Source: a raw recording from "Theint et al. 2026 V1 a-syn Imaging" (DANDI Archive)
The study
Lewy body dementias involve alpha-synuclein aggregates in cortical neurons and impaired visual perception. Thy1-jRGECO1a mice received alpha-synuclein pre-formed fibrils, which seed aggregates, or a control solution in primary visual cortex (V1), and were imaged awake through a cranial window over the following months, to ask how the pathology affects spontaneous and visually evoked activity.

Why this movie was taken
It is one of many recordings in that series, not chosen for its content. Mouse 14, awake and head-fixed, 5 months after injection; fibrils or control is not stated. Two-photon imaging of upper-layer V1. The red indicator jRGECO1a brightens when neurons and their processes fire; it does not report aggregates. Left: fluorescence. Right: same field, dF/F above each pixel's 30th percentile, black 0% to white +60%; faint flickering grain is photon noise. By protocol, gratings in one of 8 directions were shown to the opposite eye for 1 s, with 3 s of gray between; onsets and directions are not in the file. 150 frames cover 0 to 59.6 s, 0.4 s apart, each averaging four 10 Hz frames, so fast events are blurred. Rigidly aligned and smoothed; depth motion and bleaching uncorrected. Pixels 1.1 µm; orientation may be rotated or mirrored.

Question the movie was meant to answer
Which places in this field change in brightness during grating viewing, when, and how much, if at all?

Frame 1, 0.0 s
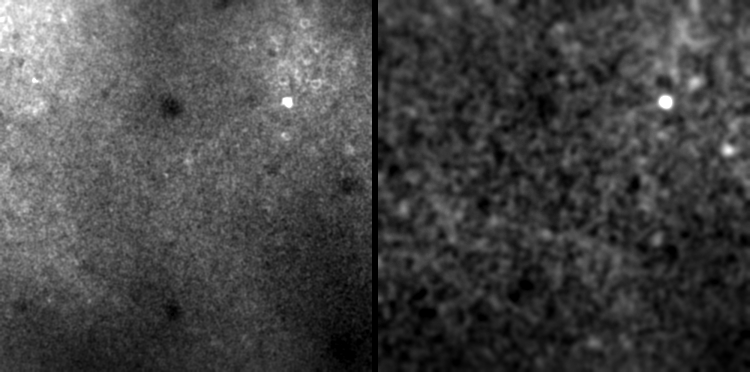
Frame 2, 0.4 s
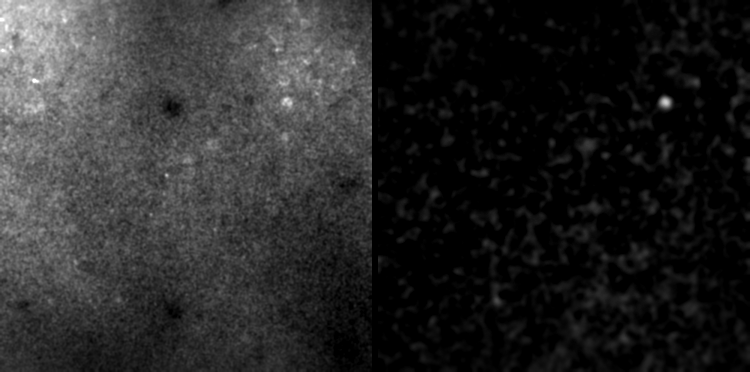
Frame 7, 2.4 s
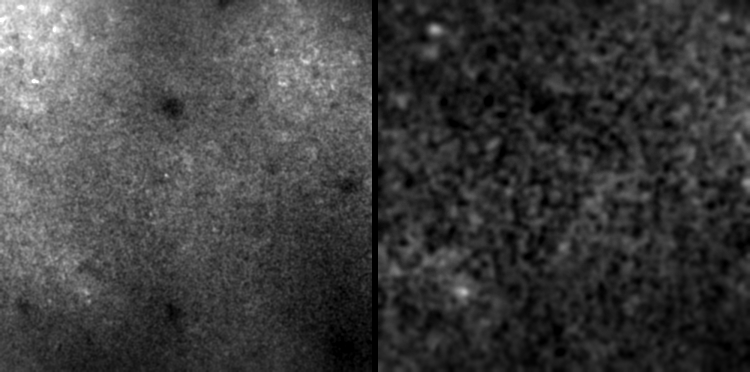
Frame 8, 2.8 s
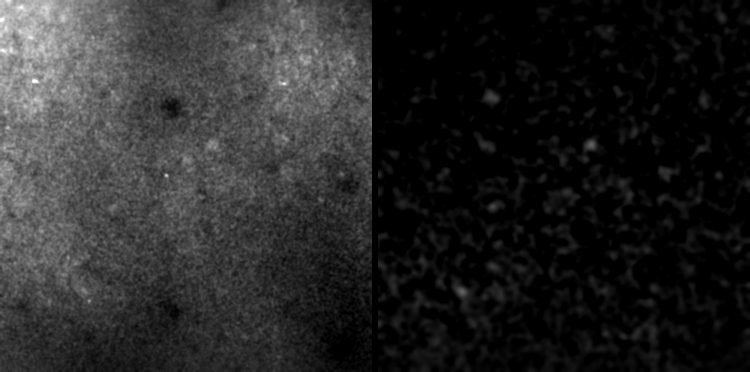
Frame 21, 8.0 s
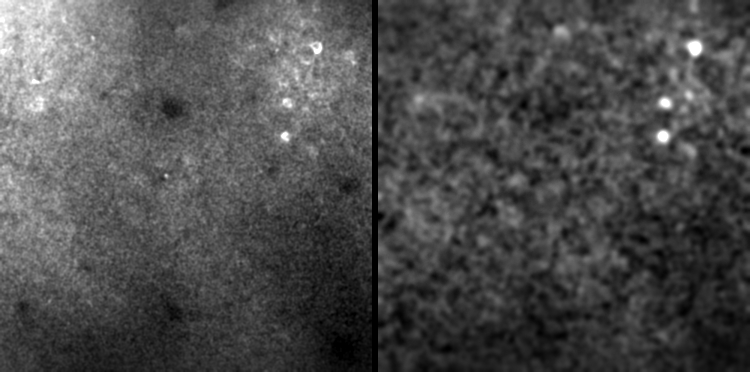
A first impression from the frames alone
Cell-specific return after 32 s implies a fixed grating order, recoverable without stimulus times. Seen: different somata return in the same sequence, at 0.0/32.0, 3.6/35.6-36.0, 8.0/40.0, 12.0/43.6-44.0 and 21.2/52.8 s, several also in raw fluorescence and with little mesh rise around them. Different cells repeat at different phases, which a single recurring movement or arousal event would not easily produce. Inference: this is an eight-direction sequence shown in fixed order, so a missing stimulus log could be rebuilt from the cells.

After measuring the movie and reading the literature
Grating responses return after 32 s, cell by cell
In this one-minute recording of mouse visual cortex, 17 of 60 cell-sized spots flash at their own moments and flash again 32 seconds later, as expected if eight moving patterns were shown every four seconds in the same order twice, but three other mice filmed in the same study do not clearly show it.

Cells in visual cortex usually prefer one direction of motion. If eight directions are shown every 4 s in an unchanging order, each cell should answer at its own place in a 32 s cycle. The reader saw such a return in stills, and the pixels confirm it in this movie.

Two tests are missing or came out against the wider claim. The clip covers under two cycles, so the order is seen to repeat once, and the full recording, stimulus log and Methods were not available. And 0 of 3 other grating movies show the return clearly, although main-like repeats put into them are found in 40/40, 40/40 and 31/40 runs.

What is seen: 17 of 62 early events, in 17 of 60 regions, recur at +32 s; 17 of 44 active regions have exactly 32.0 s as best lag. The population's self-resemblance peaks there, 0 of 2,000 shuffles of 4 s blocks match it, and it holds without the ten best regions, without any one trial and in regions chosen blind to activity. At 6 of 8 positions the frames 32 s later match best; 16 s is second and 24 s fails. Two of two black-screen movies of this mouse lack it, though they are later months.

Could processing have made it? Averaging four frames gives 0.4 s bins, of which 80 fill 32 s; that can limit precision to about 0.1 s but cannot create cell-specific pairs. I did not use the display's dF/F panel. Alignment, in-plane shift and focus proxies do not return at 32 s, and removing them with whole-field brightness leaves the peak. Frames are not duplicated. Cutting 60 s from 150 s is the real limit.

What is inferred: a repeated grating order, about 0.85 for this session, because the lag equals 8 x 4 s and cells return at different phases. Against a study-wide fixed order, mouse 284 has strong 4 s structure but similarity at three trials and not five, which a cycle of eight does not predict. 4 s locking alone is weak evidence, as one black-screen movie shows it too. I put a study-wide order at 0.2.

'Recoverable' needs trimming: cycle length and rough timing, yes, in this session; direction labels, no, since the 16 s opposite-direction lag is only a hint.

Ordered gratings are known practice (PMC8397766), as is shuffling (PMC6448874). The record gives directions and timing but not the order; the paper was unreadable. What remains new is reading the cycle from cells without a log in one session: useful annotation and a caution about confounded order, not new biology.

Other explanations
1) Shuffled order that happened to agree: about six informative positions agreeing by chance is of order 1 in 20,000 (arithmetic), but the lack of clear returns in 3 of 3 other grating mice keeps it alive; about 0.1. 2) Arousal, running or movement every 32 s: would move cells together; in-plane shift (SD 0.2 px; an imposed 0.7 px shift reads 0.75) has lag-32 r -0.24 and 0.00, focus proxies 0.10 and -0.11, none peaking at 32 s, and removing them leaves the peak. Whole-field brightness does return at 32 s, r 0.37, its top lag, so a shared part exists. About 0.02. 3) Spontaneous rhythm: 0 of 2 black-screen movies, but those are one and two months later and probably other fields. About 0.02. 4) Duplicated frames or selection of regions: noise correlation at most 0.046; activity-blind regions agree. Under 0.01.

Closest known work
Nearest: PMC8397766 (opened): mouse V1 two-photon imaging, 8 repeats of 'all 12 grating directions presented in order' with gray between. Same: an ordered grating cycle with reliable V1 responses. Differs: there the order is declared; here it is inferred from the cells without a log. What is left as new is only that inference, for one session. PMC6448874 (opened): 8 directions, gray between, pseudo-randomised order unique to each experiment. PMC6181368 (opened): Thy1-jRGECO1a, 8 directions, tuned V1 cells; order not found in the passages read. PMC8643497 (opened): no match for gratings. PMC10849505 (abstract only): learned sequences in V1. A search for recovering stimulus identity without labels gave no direct match.

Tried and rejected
Results that went against the reading: only 17 of 62 early events return, and position 24 s fails. 4 s phase locking is not specific to gratings: it is absent in grating mouse 323 (p=0.24) and present in one of two black-screen movies (rec_16235790, p below 0.002), so I do not use it as proof of visual drive. Response phases within the 4 s cycle spread from 2.8 to 1.2 s, wider than a pure onset response. Trial-pair event test: lag 8 is best in the main movie (21 against 10.2, p=0.005) but p 0.23, 0.33 and 0.91 in the other grating movies; mice 933 and 323 show lag-1 excess, like slow state change; the largest single-pair z in a black-screen movie (2.9) is close to the main one (3.1). Regions with best lag within 0.4 s of 32 s: 5 of 57, 6 of 41, 3 of 54 (gratings), 2 of 55, 0 of 7 (black) against 18 of 44 here; mouse 933 thus gives a hint, as does its lag-8 bump (0.52 +/-0.18) and whole-field lag 32 r 0.70, but neither passes the block shuffle. Circular shift of each cell is an invalid null, since it keeps the cell's own 32 s return. Earlier motion checks failed or read whole pixels only; replaced by a check. Injection slightly overstates power, as repeats were added to existing ones.

